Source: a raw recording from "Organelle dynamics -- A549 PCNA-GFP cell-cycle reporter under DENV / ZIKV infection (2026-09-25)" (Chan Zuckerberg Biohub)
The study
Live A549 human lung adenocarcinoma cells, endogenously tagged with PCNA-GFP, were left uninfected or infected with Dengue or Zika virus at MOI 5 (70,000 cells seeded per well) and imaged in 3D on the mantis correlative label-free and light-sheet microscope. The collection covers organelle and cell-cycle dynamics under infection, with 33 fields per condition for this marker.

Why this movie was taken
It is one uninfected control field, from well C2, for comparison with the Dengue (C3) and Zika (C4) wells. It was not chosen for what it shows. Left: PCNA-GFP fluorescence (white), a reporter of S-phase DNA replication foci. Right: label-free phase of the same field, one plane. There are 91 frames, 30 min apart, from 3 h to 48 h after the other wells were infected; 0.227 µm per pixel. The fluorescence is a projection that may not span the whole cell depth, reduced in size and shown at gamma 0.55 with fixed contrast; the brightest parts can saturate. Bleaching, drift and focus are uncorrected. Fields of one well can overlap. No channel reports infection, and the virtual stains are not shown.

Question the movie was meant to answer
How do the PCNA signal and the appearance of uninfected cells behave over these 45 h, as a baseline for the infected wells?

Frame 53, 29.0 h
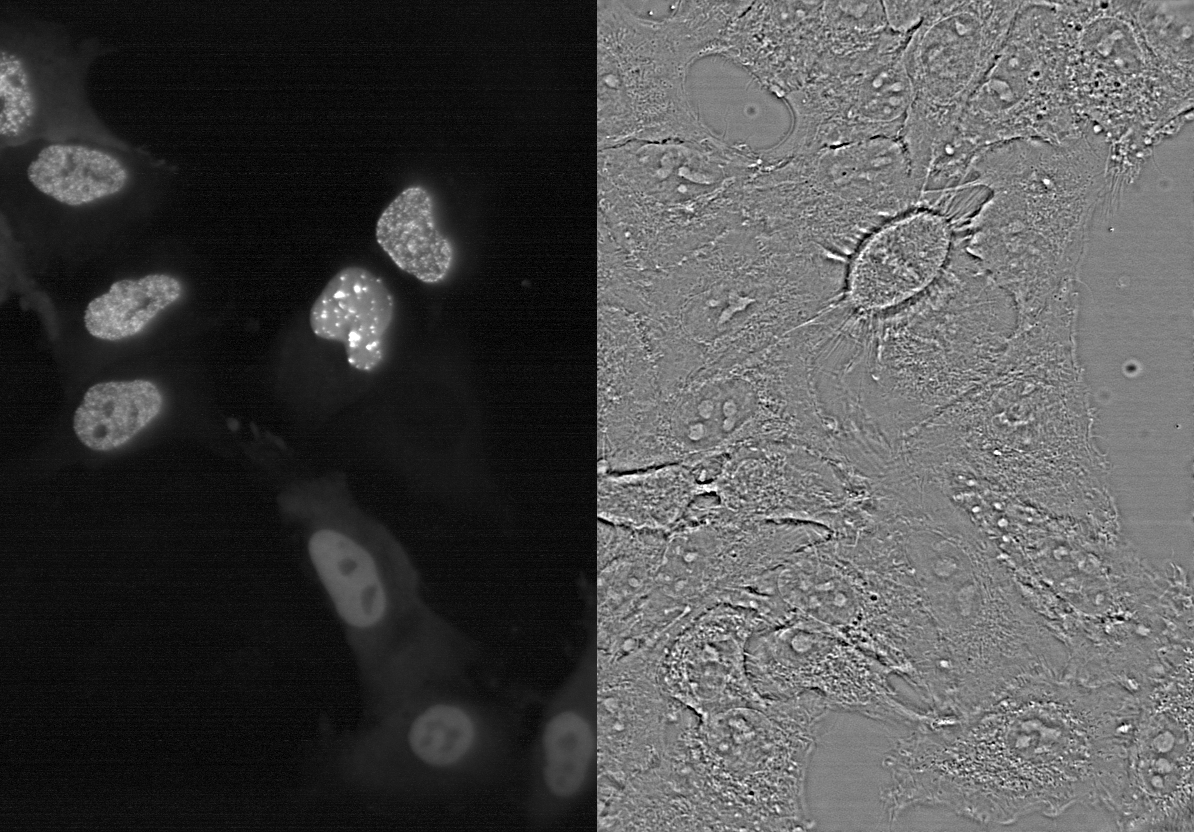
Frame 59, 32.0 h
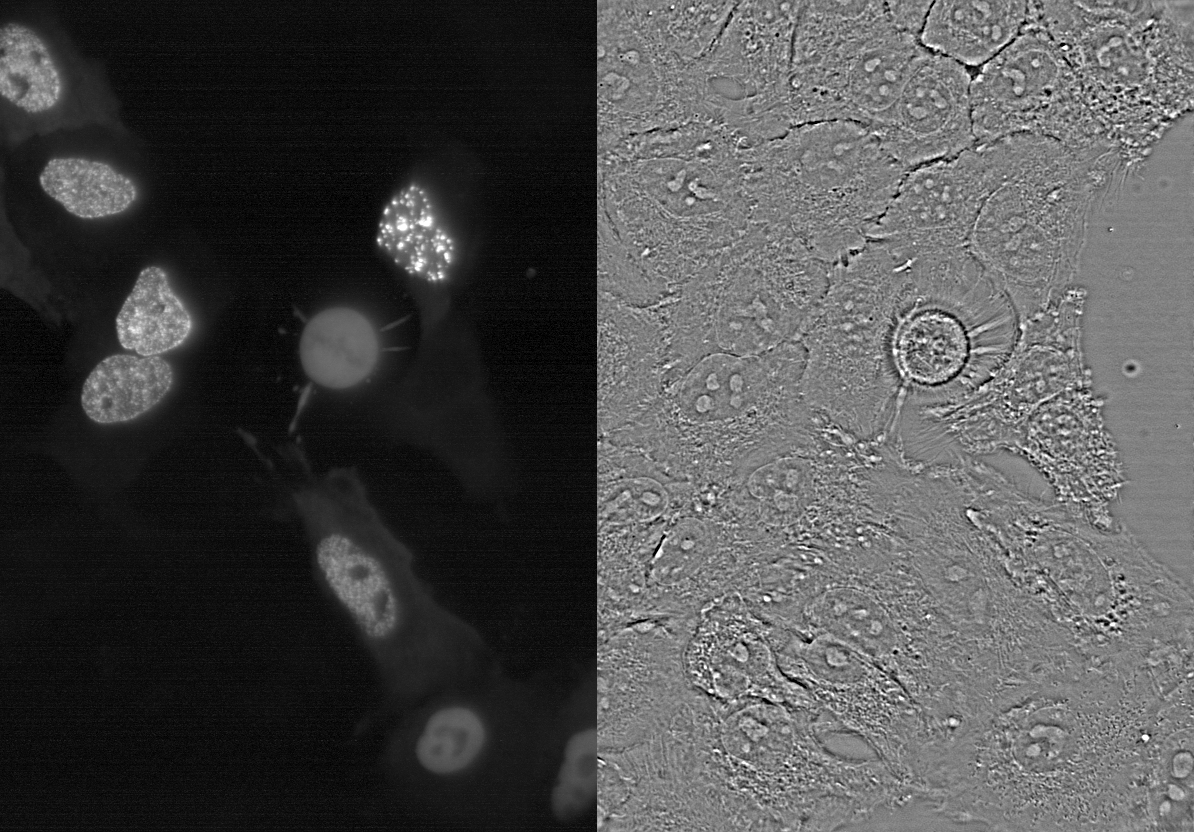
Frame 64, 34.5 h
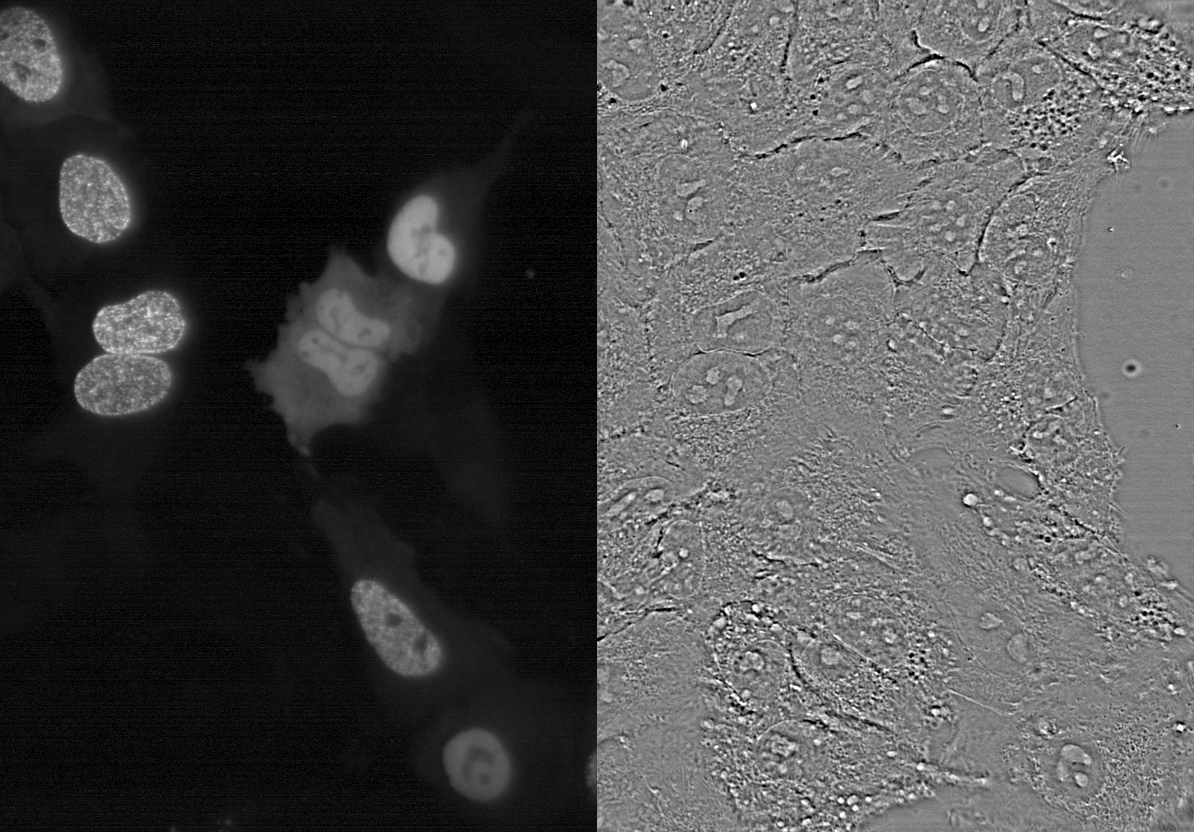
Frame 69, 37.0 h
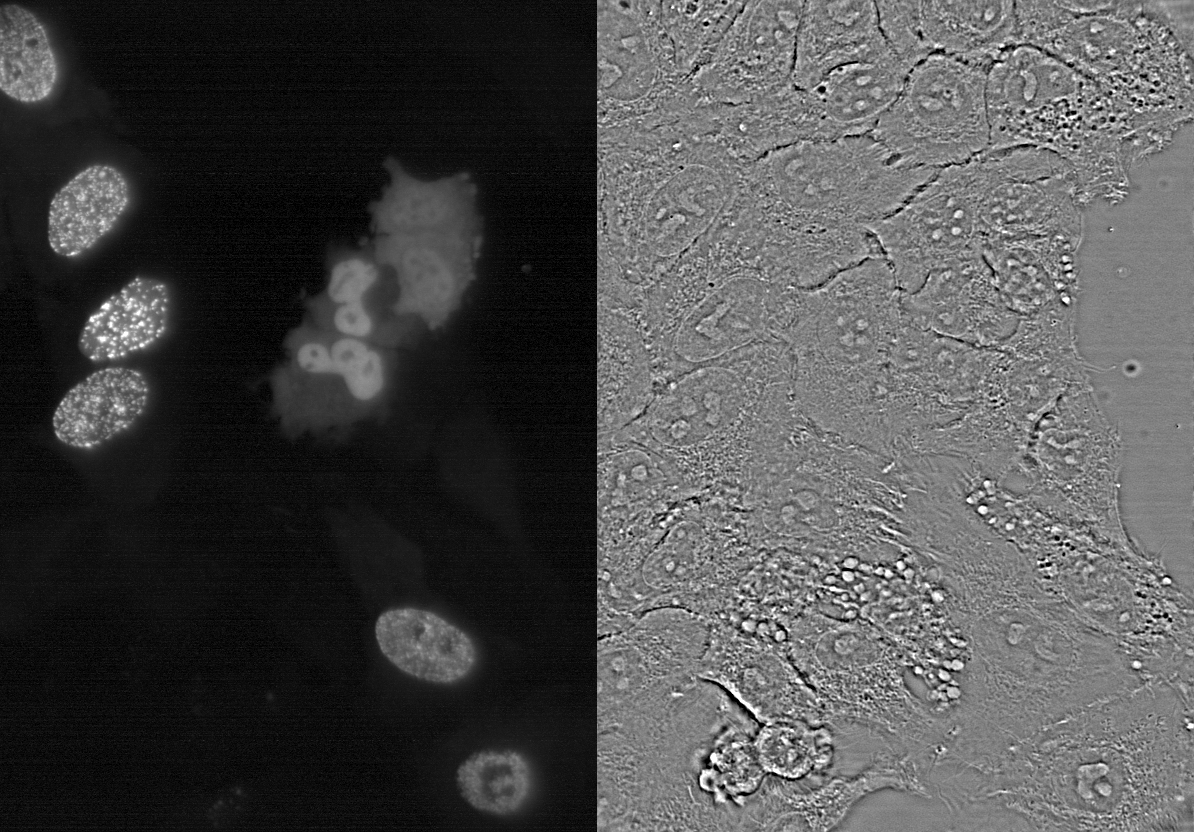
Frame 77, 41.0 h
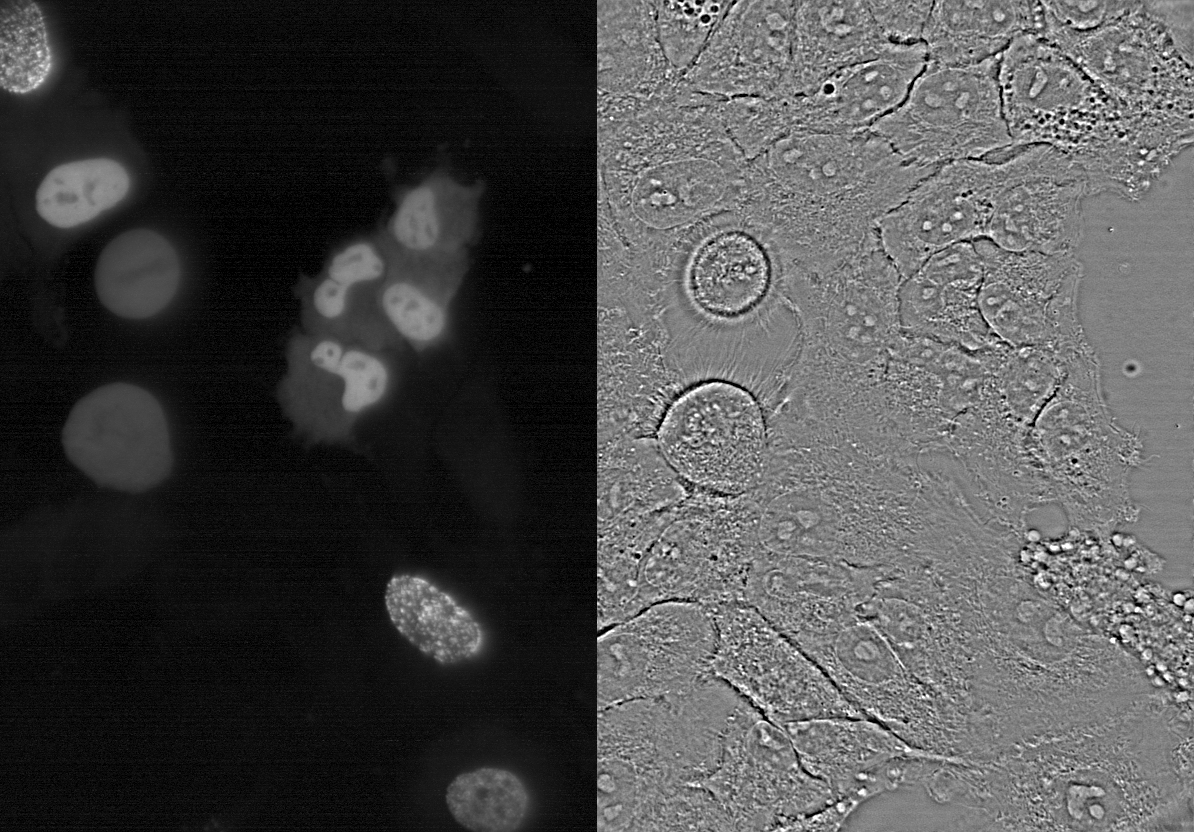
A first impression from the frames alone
A sublineage stalls in a focus-free state after long maternal S phases. Seen: the sisters replicated for about 14 and 17 h and divided by 32.5 and 35.5 h. None of their four daughters shows S foci by 48.0 h: the lobed survivor is about 15.5 h old and the slower sister's pair about 12.5 h. Their diffuse nuclear PCNA is relatively bright. Completed G1 phases elsewhere in the field were about 4-13 h, so the survivor exceeds all of them, and its sister died at about 13 h. Established elsewhere: replication stress in a mother can raise p53/p21 in daughters and lengthen G1 or cause quiescence. Inference: that memory, or crowding as gaps close, could explain the stall. The notes list the nuclei as focus-free but do not tie the whole sublineage together.

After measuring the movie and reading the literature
Four granddaughters pause before copying DNA, like many neighbours
Four granddaughters of one uninfected lung cancer cell had not begun copying their DNA 12.5-15.5 hours after birth, or before one of them died at about 13 hours; 12 of 36 other cells followed in the same well waited at least as long, and too few families were seen to say whether slow DNA copying in the mother matters.

The observation is real. Two sister cells in this uninfected field replicated DNA for about 14 h and 16-16.5 h and divided at 32.5 h and 35.5 h. None of their four daughters formed replication foci before the movie ended or, for one, before it died at 45.5 h, aged 13 h. A texture index stayed at or below 0.101 in 94 measurements of this family, while other nuclei gave 77 clearly positive readings across the same 26 frames. Projection or focus is therefore a poor explanation.

Calling it a stall is not supported. At 48 h the survivor was 15.5 h old and the other pair 12.5 h. One of the four exceeds the longest completed G1 elsewhere in the field, about 13.5 h, by about two hours. All four waits are unfinished. The bright diffuse PCNA resembles their mothers' level before S entry.

What would decide the matter cannot be done here: following the cells past 48 h, or staining for p21, Rb or damage. Two counts also lean the first reader's way. None of 15 other daughters in this field waited 15.5 h, although six were cut off at 5-6.5 h. Daughters of mothers with S of 14.5-16.5 h were still waiting at 12.5 h in 5 of 8 cases, against 0 of 5 for 12.5-13 h.

The rest speaks against. Mothers with S of about 11 h gave 2 of 2 waiting daughters. In field 0138 a 14.5-15 h mother gave daughters that replicated after 5-6.5 h. Rank concordance between maternal S and daughter wait is 0.48 over 11 families without this sublineage and 0.55 with it, where 0.5 is none (p = 0.51 and 0.37). The sample is small, so a weak or moderate effect is not excluded.

Long waits are common in this well. Of 36 other daughters in five fields, 12 waited at least 15.5 h, ten still focus-free at 19-34 h; an estimated 46% remain waiting after 12 h. Both sisters were waiting at 12.5 h in 5 of 13 informative pairs. These fields share one well and are not independent replicates.

The best explanation is the ordinary wide spread of A549 G1 and spontaneous quiescence, seen through a short window. About 21% of unperturbed A549 cells show low CDK2 after mitosis, dependent on p21 (PMC11876327). Inherited replication damage acts through p53 and p21 in RPE1 (PMC5364389) and could contribute; crowding was not measured. Both remain untested. Others found phase durations uncoupled yet correlated between sisters (PMC6423720), so sisters can wait together without a long-S cause. Nothing is established as new.

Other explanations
1. p53/p21 memory of maternal replication damage: about 20% as a contributor. For: shown in RPE1 (PMC5364389), p21-dependent quiescence in A549 (PMC11876327); lobed nuclei and one death in A's daughters; the 0 of 5 versus 5 of 8 split above. Against: 2 of 2 in the short-S bin, C about 0.5, long-S mothers with fast daughters. S duration is not a damage readout and no marker exists.

2. Crowding / contact inhibition: about 15% as a contributor. For: gaps close with time. Against: the cluster still lies near an open gap at 48 h; field 0159 cells in a field with a large gap stay focus-free 30-34 h. Local density was not measured.

3. Missed S phase: under 2%. Neighbours score positive in the same frames, S lasts many hours, nucleoli are sharp. The projection could hide foci outside its depth, but not selectively for four nuclei over 12 h.

4. Misshapen or aneuploid nuclei: about 10%. For: a lobed daughter in field 0135 (born about 22.5 h) waits to 48 h. Against: lobed neighbours there enter S within about 6-7 h.

5. Light dose or slowing with imaging time: about 10%, not separable here; long waits also occur in cells born at 14 h (field 0159).

Rivals overlap and can act together, so these do not sum to 100%.

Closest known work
PMC11876327 (opened; passages), nearest: unperturbed A549 with endogenous mRuby-PCNA and a CDK2 sensor; about 21% have low CDK2 after mitosis, p21-dependent; p21 loss shortens G1 largely by removing prolonged G0/G1. Same: line, reporter type, long focus-free wait after mitosis. Differs: molecular readouts; no maternal-S test in the passages read. Left as new here: nothing established.

PMC5364389 (opened; passages): RPE1; maternal S-phase damage drives p21 and daughter G1 arrest; aphidicolin lengthens S and raises daughter arrest from 13.2% to 62.5%; sister G1 lengths correlate (R = 0.53). Same: proposed mechanism. Differs: cell type, direct evidence.

PMC6423720 (opened; passages): PCNA-mCherry in RPE, U2OS, H9; no strong correlation between phase durations, none between mother G2 and daughter G1, sisters correlate. Maternal S versus daughter G1 not seen in the passages read.

PMC5464964 (opened; passages): endogenous PCNA reports all phases; its loss marks quiescence in several primary and non-transformed types, not HeLa. So bright PCNA does not by itself show quiescence.

PMC10359942 (abstract only): maternal p21 in G2/M instructs daughter quiescence under glucose withdrawal.

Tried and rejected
Defocus or missed foci: rejected by positive controls and sharp nucleoli. PCNA decline as an arrest marker: not informative; this family's signal rises then levels or still rises, while long-waiting cells elsewhere fall, plateau or rise. Maternal S as predictor: near-null, low power. The a check table was a draft with some wrong or missing entries and is superseded by checks. The 36 daughters were entered by hand from automatic tracks and frames; onsets are good to about 0.5-1 h, touching nuclei sometimes merge, and key long-wait lineages were checked by eye. The field 0135 birth is about 1 h earlier than entered (frame 40), which only lengthens its wait to about 25.5 h. Four of five movie openings were used, all on uninfected fields.

